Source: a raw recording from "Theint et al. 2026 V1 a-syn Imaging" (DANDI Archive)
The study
Lewy body dementias involve alpha-synuclein aggregates in cortical neurons. The authors inject primary visual cortex (V1) of Thy1-jRGECO1a mice with alpha-synuclein pre-formed fibrils, which seed aggregates, or a control solution, and image the awake mice through a cranial window over the following months.

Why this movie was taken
It is one of many sessions collected to measure spontaneous and visually evoked activity; this one is 1 month after injection, and the file does not say which injection. Two-photon imaging of upper-layer V1, head-fixed. Left: jRGECO1a fluorescence, a red calcium indicator that brightens when neurons fire; it does not report aggregates. Right: same field, dF/F against each pixel's 30th percentile, 0% (black) to +76% (white); faint flickering grain is photon noise. By protocol, gratings in one of 8 directions drift for 1 s with 3 s of gray between; onsets and directions are not in the file. Excerpt of raw frames 419-1018 of 1500 (10 Hz), 4 averaged per frame (0.4 s), 0-59.6 s; 1.1 µm pixels. Rigidly aligned, smoothed; motion in depth and bleaching uncorrected.

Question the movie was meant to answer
Which neurons in this field are active during grating presentation, when, and how strongly?

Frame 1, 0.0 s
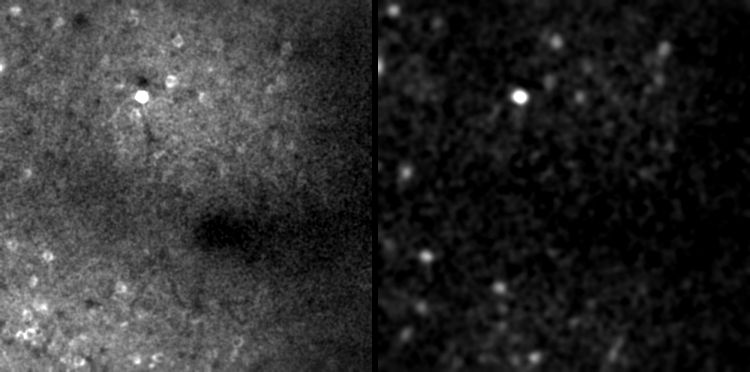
This is a patch of upper-layer V1 in an awake mouse, where the labelled cells are mostly excitatory pyramidal neurons, since the Thy1 promoter favours them. When such a neuron spikes, calcium enters through voltage-gated channels and binds jRGECO1a, which brightens within a fraction of a second and fades more slowly as calcium is pumped out. Many V1 neurons in mice prefer particular grating orientations or directions, so each 1 s grating should recruit only a subset, on top of spontaneous firing and changes with arousal or running. Seeded alpha-synuclein could alter this balance, but neither the aggregates nor the injection type can be read here.

Activity is now sparse. One neuron in the upper field is well above its own baseline, saturating the dF/F scale, so it has probably just fired a burst; its soma is filled with signal, whereas several others are rings, as expected when the indicator is kept out of the nucleus. About a dozen scattered cells show weaker rises, which may be modest firing or the decay of earlier transients, and the surrounding neuropil is near baseline. The dark central band is probably a shadow from an overlying vessel, so silence there is uninformative. Whether a grating is on cannot be told from one frame.

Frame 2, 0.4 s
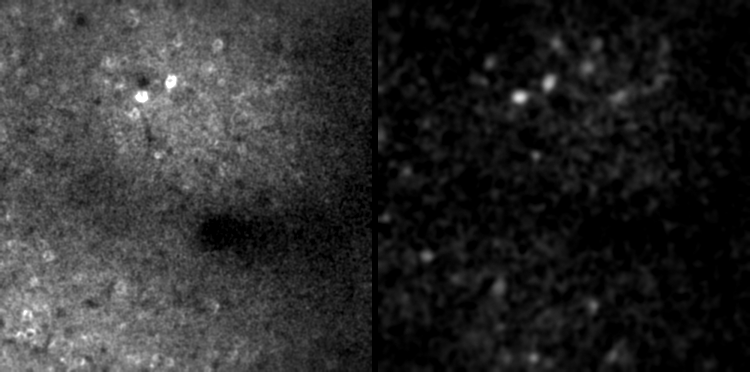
Activity is passing from one small set of neurons to another rather than rising across the patch. The brightest neuron has begun to fall from saturation, as expected if its burst has ended and calcium is being cleared, while a close neighbour that was only weakly active has climbed sharply and has probably just fired several spikes. Its soma was a ring and now looks nearly filled, so a filled soma here may partly reflect brightness rather than indicator in the nucleus.

Several cells along the left side dim together, most losing much of their signal within 0.4 s. That fits jRGECO1a's fairly fast decay, so their earlier rises were probably fading transients, although a small shift in depth could add to it. A few other somata rise weakly, close to the noise, and the neuropil stays near baseline. With so few cells recruited, spontaneous firing and a grating response remain equally possible.

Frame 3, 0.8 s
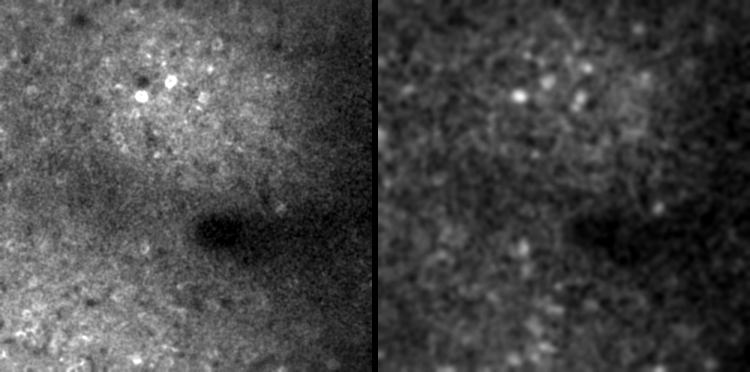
The patch has shifted from a few active cells to a broad rise in activity. Neuropil calcium, from the mingled dendrites and axons of many labelled neurons, has climbed to roughly 15% above baseline across most of the field within 0.4 s, while the vessel shadow stays dark. So widespread a rise suggests shared drive, either a grating volley or a change in arousal or running; its timing alone cannot separate them.

A new subset of somata joins in: a close pair beside the two brightest neurons, a cell near the vessel shadow and a cluster in the lower field, which probably fired in this interval. The neighbour that had just climbed holds about the same level, so over the raised neuropil its own signal has probably begun to fall. The brightest neuron holds near saturation, so its burst may not have ended as I suggested, although added neuropil signal could mask decay. Some earlier rings have vanished as other cells sharpen, so movement in depth, common when a mouse runs, may contribute.

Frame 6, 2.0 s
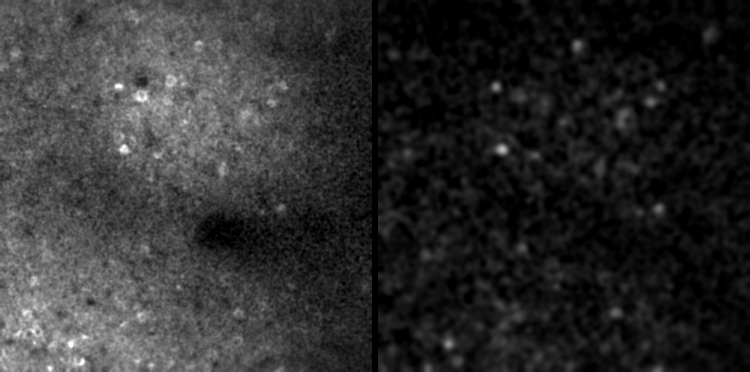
The shared rise has ended, after recruiting different neurons in turn. Neuropil calcium stayed up for roughly a second, then fell to near baseline within the last 0.4 s. That span would suit a 1 s grating, but a brief arousal or running bout would too. Such a fast fall is plausible for jRGECO1a once input stops; a depth shift could add to it, although several rings remain in place.

The brightest neuron faded early and is a ring again, so its burst had ended and its filled look was mostly brightness. The neuron beside the vessel shadow, one in the lower field and several in the upper field brightened over the next 0.8 s, probably firing repeatedly, then dimmed with the neuropil. One soma below the first bright pair lit up only as the rest declined. It may be an offset response or spontaneous firing; repeats across trials would be needed to tell.

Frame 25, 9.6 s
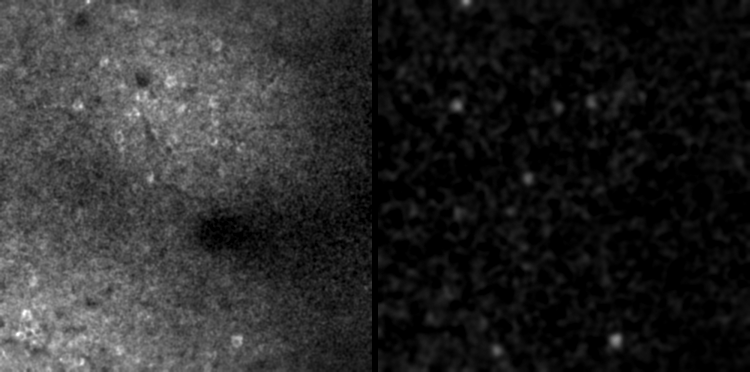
The patch runs through sparse, rotating activity, a weak shared lift and then a second broad rise. By 2.4 s neuropil is back at baseline, but firing is not over: at 2.8 s a bottom-edge neuron saturates and the neighbour of the first bright cell bursts again. The late-lit soma below the first bright pair is dark by 2.4 s, so its response was brief.

Neuropil lifts modestly at 4.8-5.2 s, about 4 s after the first rise, with a lower-left cluster active to 5.6 s. The patch is then very quiet, below baseline at 6.0-7.2 s. A second rise spans 7.6-8.4 s, led by saturating somata in the upper and lower fields, with another upper-field neuron and a thin process, probably a dendrite, bright at 8.4 s. It has collapsed by 8.8 s.

This second rise comes about 7 s after the first, so it fits the 4 s grating cycle poorly, while the 5.2 s lift fits well. One lower-field soma is bright at 1.6, 5.2-5.6 and 9.6 s, and the bottom-edge neuron also recurs at 1.6, 5.2-5.6 and 9.2 s. Three near-4 s repeats make both candidates for visual drive, although the bottom-edge burst at 2.8 s is off that timing.

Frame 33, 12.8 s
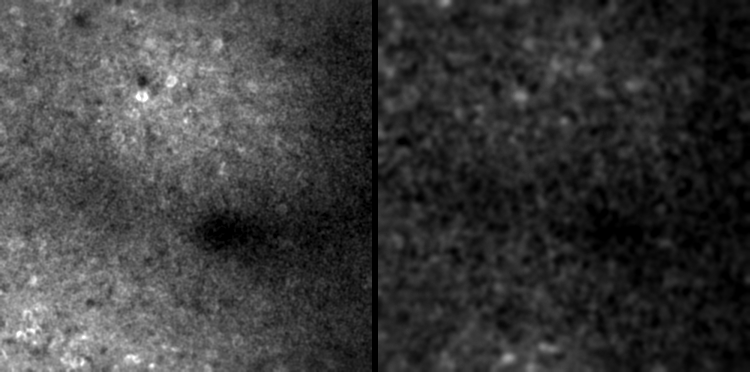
The patch goes quiet, then a small group of neurons fires before activity turns diffuse again. At 10.0 s a lower-field soma is active with the neuron about 30 µm from the small dark spot in the upper field, the spot probably being a vessel cross-section. This is the neighbour that climbed at 0.4 s. By 10.8 s almost nothing exceeds its own baseline, neuropil included. Shared input may have dropped, though depth or illumination could contribute to so uniform a dip; several rings remain in place.

By 11.6 s three neurons farther from the dark spot and one compact soma above the vessel shadow have brightened, probably from separate bursts, with little neuropil rise. The 30 µm neuron fires again at 12.0-12.4 s, so its activity comes in short bouts.

By 12.8 s neuropil has risen broadly to about 10%, and the neuron touching the spot brightens. This comes about 5 s after the rise that began at 7.6 s, but 12 s, three grating cycles, after the first at 0.8 s. It therefore fits a 4 s cycle with the first rise and the 5.2 s lift, though nothing rose at 9.2 s; running or arousal remain possible.

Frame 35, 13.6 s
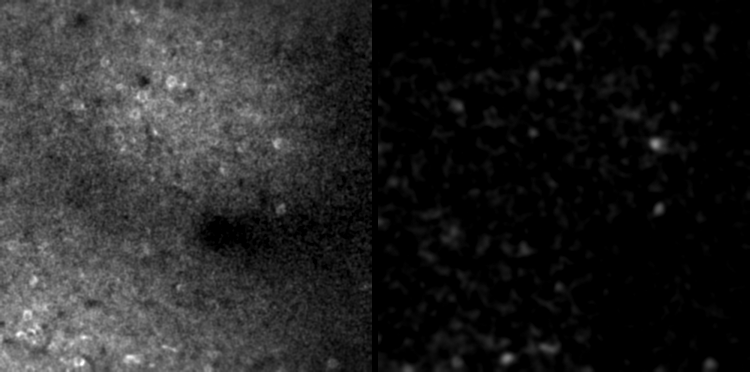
The shared rise has ended, leaving a few neurons active against quiet neuropil. Neuropil calcium eased by 13.2 s, then fell to or below baseline across the patch by 13.6 s. It was therefore elevated for only about a second, much like the first broad rise. That again suits a brief volley, from either a grating or a short arousal change.

The neuron touching the small dark spot, which had brightened only at 12.8 s, had already lost most of its signal by 13.2 s, so its bout ended before the neuropil collapsed. Two somata on the far side of the upper field, one close to the vessel shadow, emerged weakly at 13.2 s and strengthened while the neuropil dropped. They probably fired late, as delayed or offset responses or spontaneously. However, several other rings sharpen in the raw image too, so a depth shift may have brought them into focus. One lower-field soma stays elevated throughout, suggesting continued firing or slow decay.

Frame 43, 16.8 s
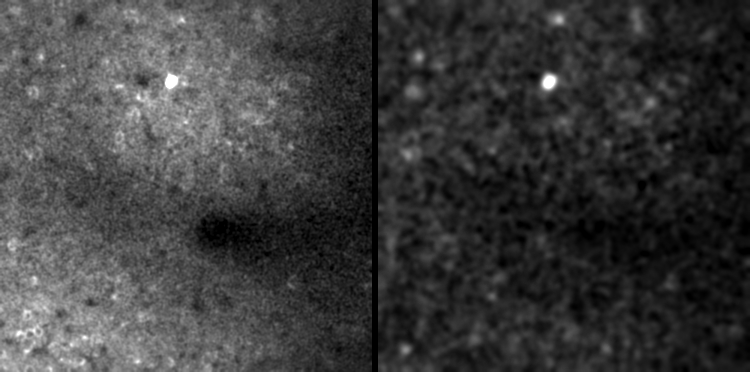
The patch passes through brief, local bursts, then one neuron fires strongly as shared activity returns. At 14.0 s a lower-field soma flares, along with the bottom-edge neuron. By 14.8 s they have given way to a lower-left group, the neuron touching the small dark spot and the compact soma above the vessel shadow, with only a modest neuropil lift. Most fade within 0.4 s. The spot-touching neuron remains in place as a ring, so its drop is probably calcium clearance; in the visual cortex of Thy1-jRGECO1a mice the indicator half-decays in 110-180 ms [PMC6181368].

After near-silence at 15.6 s, a different cell, the neuron about 30 µm from the spot, saturates by 16.4 s and stays there, suggesting sustained firing, while the weaker signal touching it fades. The spot-touching neuron stays a dim ring throughout. Neuropil rises broadly only by 16.8 s, so this burst began before the shared rise and is not just neuropil contamination. The rise comes 4.0 s after the one at 12.8 s, further supporting grating-locked input. The 14.8 s lift falls between them, however, so spontaneous or arousal-driven activity probably contributes as well.

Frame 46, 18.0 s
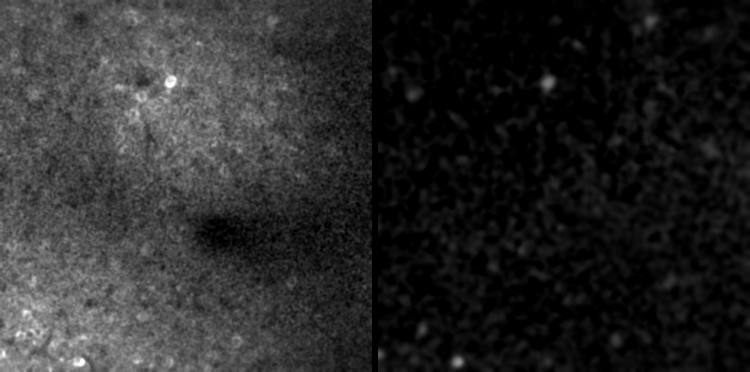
A shared rise on the 4 s cycle peaks and ends, its recruitment passing between neurons within about a second. Neuropil climbs to about 13% at 17.2 s, and a wider set of somata joins in: two near the left edge, a lower-left cell, two below the small dark spot and one below the vessel shadow. The saturated neuron about 30 µm from the spot is already fading as this happens, so its burst was at least partly its own.

By 17.6 s neuropil is falling, while a soma on the other side of the spot and several lower-field cells, including the bottom-edge neuron, are brighter, probably firing later. By 18.0 s almost everything is near baseline.

Much of this set had also joined the first rise: one left-edge soma, a top-edge neuron, the pair below the spot, the soma below the vessel shadow and a lower-field soma fired at 1.2-1.6 s, 16 s or four grating cycles earlier. A specific ensemble returning on the grating cycle suits visual drive better than a chance arousal event. If the order of directions is fixed, opposite directions could be 16 s apart, but the order is not in the file. Depth movement may exaggerate the fall.

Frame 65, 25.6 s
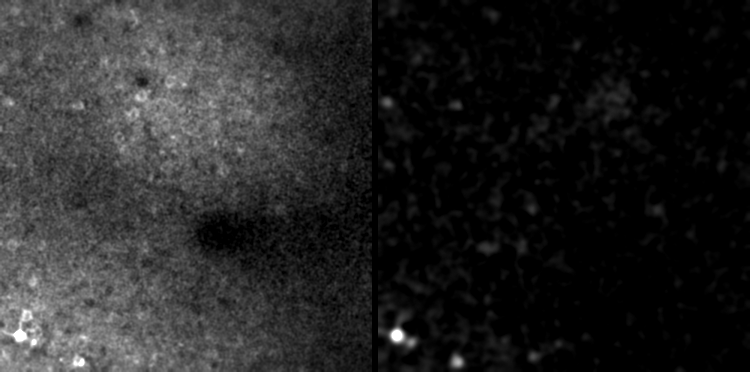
The patch alternates brief firing by single neurons with weak shared rises, and a candidate grating-responsive cell emerges. After near-silence at 19.2 s the compact soma above the vessel shadow flares almost alone at 20.4 s. Neuropil lifts weakly at 20.8-21.6 s with several left-side and lower somata, is low at 23.2 s while the neuron about 30 µm from the small dark spot fires again, and rises modestly from 23.6 s, peaking at 24.8 s. These small peaks roughly fit the 4 s cycle, the second starting early.

The bottom-edge neuron peaks at 17.6, 21.6 and 25.6 s, exactly 4.0 s apart, and is dim between. It also fired at 1.6, 5.6, 9.2 and 14.0 s, so it has responded in seven successive cycles. It is now the best candidate for visual drive, perhaps with broad direction tuning. It is not the lower-field soma of 9.6 s, which lies elsewhere and recurs independently.

A lower-left neuron begins firing at 24.8 s and saturates at 25.2-25.6 s, outlasting the neuropil, with thin processes, probably proximal dendrites, visible around it. A strong burst whose spikes spread into the dendrites would explain this; a depth shift could add brightness.

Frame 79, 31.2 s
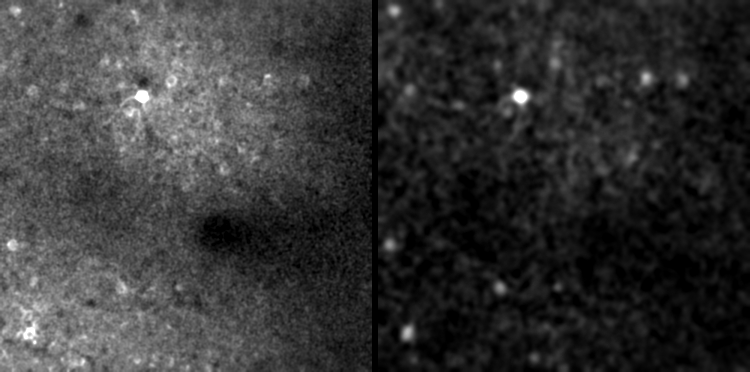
The patch moves from one neuron's firing through two shared rises about 2 s apart, only one of them on the grating cycle. The saturated lower-left neuron has lost most of its signal by 26.4 s while still visible in the raw image, so its calcium was probably cleared after the burst. The neuron about 30 µm from the small dark spot is active for over a second, 26.8-28.0 s, against quiet neuropil, then fades while remaining a ring. Since the indicator clears within about half a second, it probably kept firing.

Neuropil rises at 29.2-29.6 s with several upper-field somata, on the expected 4 s timing. The bottom-edge neuron is silent in this cycle, but the other lower-field candidate is active at 29.6 s. Missing one cycle does not weaken the case for visual drive, because a direction-tuned neuron should skip some gratings.

Neuropil is below baseline at 30.4 s but up again at 31.2 s with a largely different upper-field set. This second rise is off-cycle, so arousal, running or spontaneous input probably contributes. The neuron touching the spot now saturates, with faint processes curving away from it, probably dendrites.

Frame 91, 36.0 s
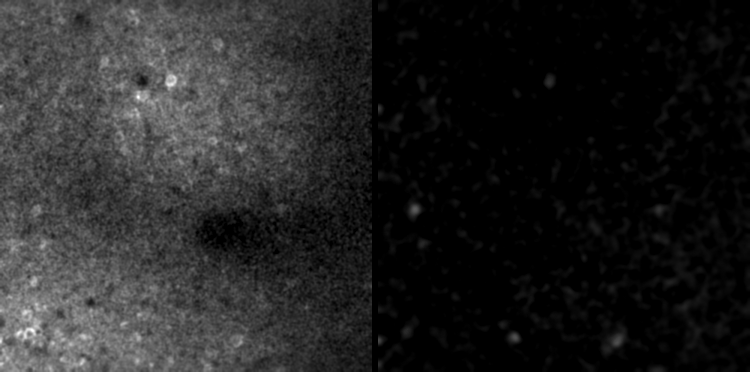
The patch passes from off-cycle firing into a strong shared rise that repeats the first one of the movie, then into single-cell bursts and near-silence. The neuron touching the small dark spot stays saturated from 31.2 to 32.4 s, joined by its lower neighbour, a left-edge soma and others. By 32.8 s it is a ring again while neuropil peaks, at about 11%, so its firing led the shared rise.

That peak, at 32.8-33.2 s, comes 16 s after 16.8-17.2 s and 32 s, eight grating cycles, after the first. At 33.2-33.6 s the cells recruited are largely those of 1.2-1.6 s: the soma beside the vessel shadow, one in the lower field, one left of the spot and several in the upper field. The soma below the spot then fires at 34.0 s as it did at 2.0 s. An ensemble returning in the same order after eight cycles is strong evidence for grating drive and suggests the eight directions come in a fixed order.

The compact soma above the shadow is active at 34.0-35.2 s. The neuron 30 µm from the spot saturates at 35.2-35.6 s and is a faint ring by 36.0 s, which clearance alone can explain. The field-wide dip may include a depth or illumination change.

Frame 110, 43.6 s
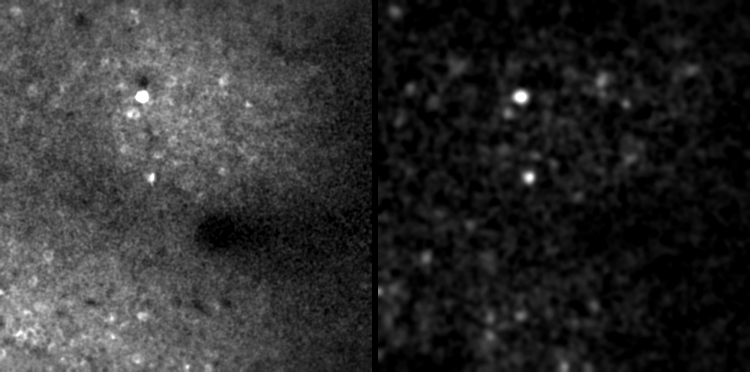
The patch leaves near-silence through a weak on-cycle lift and then repeated off-cycle bouts of two neighbouring neurons. At 37.2-37.6 s neuropil barely rises, but both lower-field candidates and a lower-left cluster fire, much as at 5.2-5.6 s, 32 s earlier. So tuned somata can respond with little neuropil signal.

The neuron touching the small dark spot is active at 38.4-38.8 s, dim at 39.2 s, strongest at 39.6 s and a dim ring by 41.2 s. Its neighbour 30 µm from the spot is bright at 38.0-39.2 s, so the two fire in separate bouts rather than as one unit. A lower-left soma takes over at 40.4 s. After another lull the spot-touching neuron saturates at 43.2-43.6 s, and the compact soma above the vessel shadow brightens with it, probably a bursting cell cut near its edge.

Neuropil is only about 5% above baseline at 39.6 and 43.6 s, both between expected grating responses, and little rises at the expected 41.2 s. This firing is therefore probably spontaneous or linked to arousal or running. It does not count against grating drive at other times. Movement in depth may add to it but is unlikely to explain such intense firing alone.

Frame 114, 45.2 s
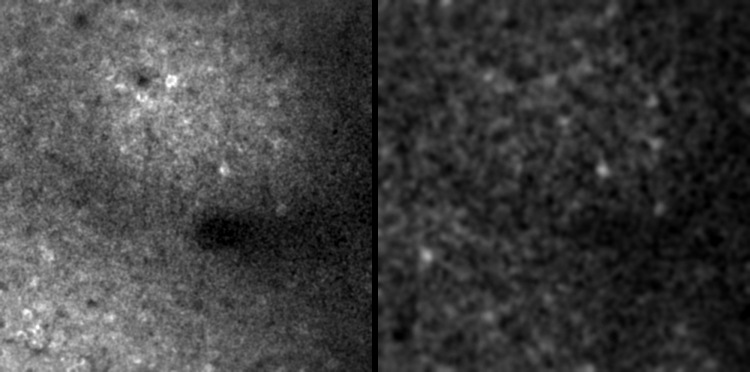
The patch passes its firing through different neurons within a second, then shifts to a diffuse rise. By 44.0 s the neuron touching the small dark spot has fallen from saturation but persists as a ring, so calcium clearance probably explains much of the drop. The compact soma above the vessel shadow fades too, as lower-field somata brighten. By 44.4 s a soma above the spot and two lower-left cells are near or at saturation, then drop by 44.8 s, when one neuron on the far side of the upper field brightens. Neuropil is modestly up, about 6%, through this off-cycle sequence.

At 45.2 s neuropil doubles to about 12% across both fields with few strong somata, suggesting weak, distributed input. This is 12 s after the 33.2 s peak and 28 s after the one at 17.2 s, so it falls on the grating cycle. Neuropil pools the processes of many cells, and its responses to gratings in mouse V1 are more reliable than those of nearby somata [PMC5519560], which suits a volley that is clear in neuropil first. However, many lower-field somata vanish as it rises, so the plane may have shifted too.

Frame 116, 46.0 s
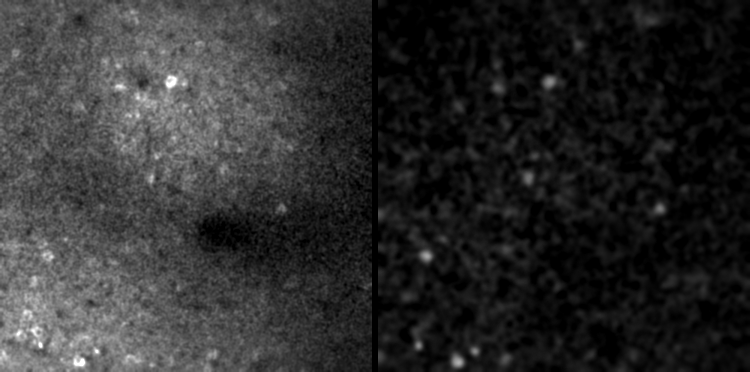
The diffuse rise gives way to strong firing in a few neurons, then to quiet. By 45.6 s neuropil is already falling, yet the ring 30 µm from the small dark spot nears saturation, as do a neuron on the spot's other side and a lower-left neuron already mildly active. The ring was in view beforehand, so its jump is probably a burst. Here the strongest somatic signals follow the neuropil peak, unlike the spot-touching neuron's bouts, so shared input may have helped bring these cells to threshold.

By 46.0 s neuropil is close to baseline. The ring and the lower-left neuron have dimmed but persist, fitting calcium clearance, while the compact soma reappears above the vessel shadow and the bottom-edge neuron stays up.

The rise lasts well under 1 s, but its timing fits the 4 s cycle and so do some of its cells: the bottom-edge neuron and the soma beside the vessel shadow both fire at 45.6 s, as both did at 1.6 and 33.6 s. That makes it moderate evidence for grating drive. Lower-field somata also sharpen as it ends, so a transient depth shift may have contributed.

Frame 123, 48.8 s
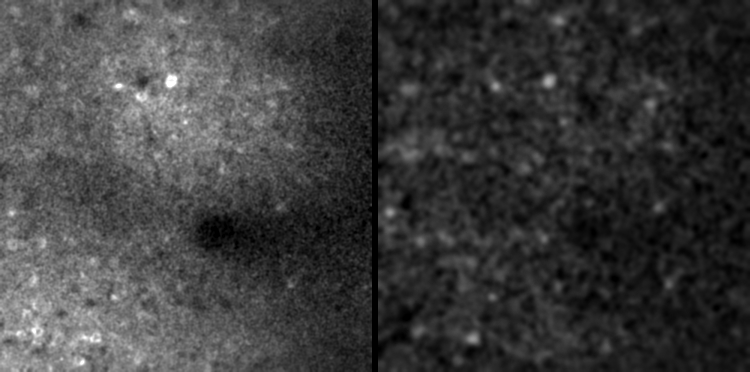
The patch falls quiet, then refills in two steps. Neuropil is within about 3% of baseline through 47.2 s while the ring 30 µm from the small dark spot is active almost alone, bright at 46.4 and 47.2-47.6 s but dim at 46.8 s. A soma on the far side of the upper field peaks at 46.8 s instead, dims at 47.2 s and recovers by 47.6-48.0 s. With an indicator that half-decays in under 0.2 s, separate bursts can explain this alternation, though small depth shifts may add to it.

By 48.0 s neuropil lifts and the neuron touching the spot rises to over half the display range, joined by neighbours and a left-edge soma. Neuropil then dips at 48.4 s while these somata stay active and the ring rebrightens, so their firing again leads the larger rise.

At 48.8 s neuropil rises across the patch as the spot-touching neuron fades to a ring. This falls 16 s after the rise at 32.8 s and 32 s, eight grating cycles, after the one at 16.8 s. The fourth strong rise in a 16 s series (0.8, 16.8, 32.8, 48.8 s) is hard to attribute to chance and supports visual drive.

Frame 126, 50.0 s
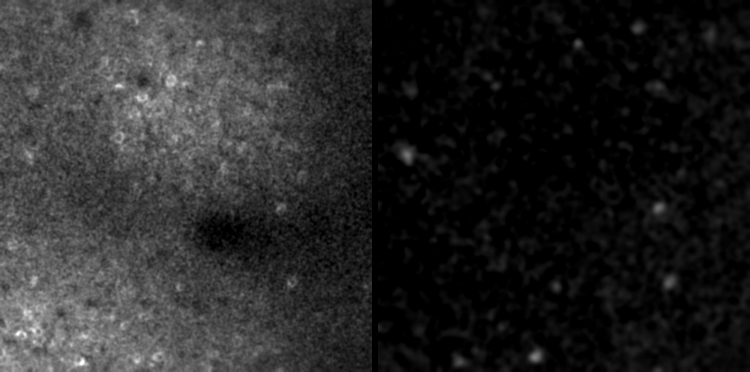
The patch completes the shared rise with the same ensemble as 32 s earlier, then drops abruptly. At 49.2 s neuropil peaks near 14%, and two left-edge somata, a lower-left cell, a close pair beside the small dark spot and a soma below the vessel shadow brighten, with the ring 30 µm from the spot strongly active. By 49.6 s the neuropil and this ring are fading, while a neuron below the spot brightens, probably from a slightly later burst.

At 50.0 s neuropil is near baseline. The ring and the later neuron remain visible, so calcium clearance plausibly explains their fall, and one left-edge soma decays more slowly or fires longer. Some lower-field somata change visibility, so the plane may have shifted a little.

Onset, peak and fall come 32 s after those at 16.8-18.0 s, and the left-edge, lower-left, top-edge and shadow-side cells are the same ones that fired then. Running or arousal could set the timing of a general rise, but would not readily select the same cells after eight grating cycles. Grating-locked drive is the best explanation, with the eight directions probably repeating in order, although the stimulus record is needed to name the direction.

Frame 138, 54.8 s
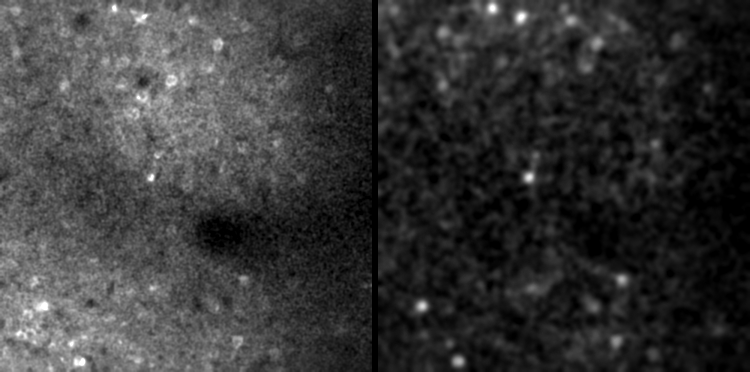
The patch passes from lower-field bursts into near-silence, then through a weak on-cycle response and an off-cycle rise. At 50.8-51.2 s one lower-field soma and two lower-left neurons fire, a process running alongside the latter, probably a dendrite, while neuropil falls below baseline. By 51.6 s almost everything is below baseline, perhaps with some depth or illumination change.

At 52.4 s upper-field neuropil lifts while a soma above the vessel shadow nears saturation and a left-edge soma brightens, slightly before the cycle would predict; both have largely faded by 53.2 s. At 53.2-53.6 s, on the cycle, neuropil rises only weakly, but both lower-field candidates fire. The bottom-edge neuron saturates by 54.0 s and holds to 54.4 s as neuropil eases. It had also responded at 21.2-21.6 s, 32 s earlier. An upper-field neuron peaks at 54.0 s and then dims to a ring, fitting calcium clearance.

At 54.4-54.8 s neuropil rises again, to about 8%, with a lower-left neuron, two top-edge cells and the compact soma above the shadow, which bears a thin process, probably a dendrite. This rise is off-cycle, so arousal or spontaneous input probably contributes.

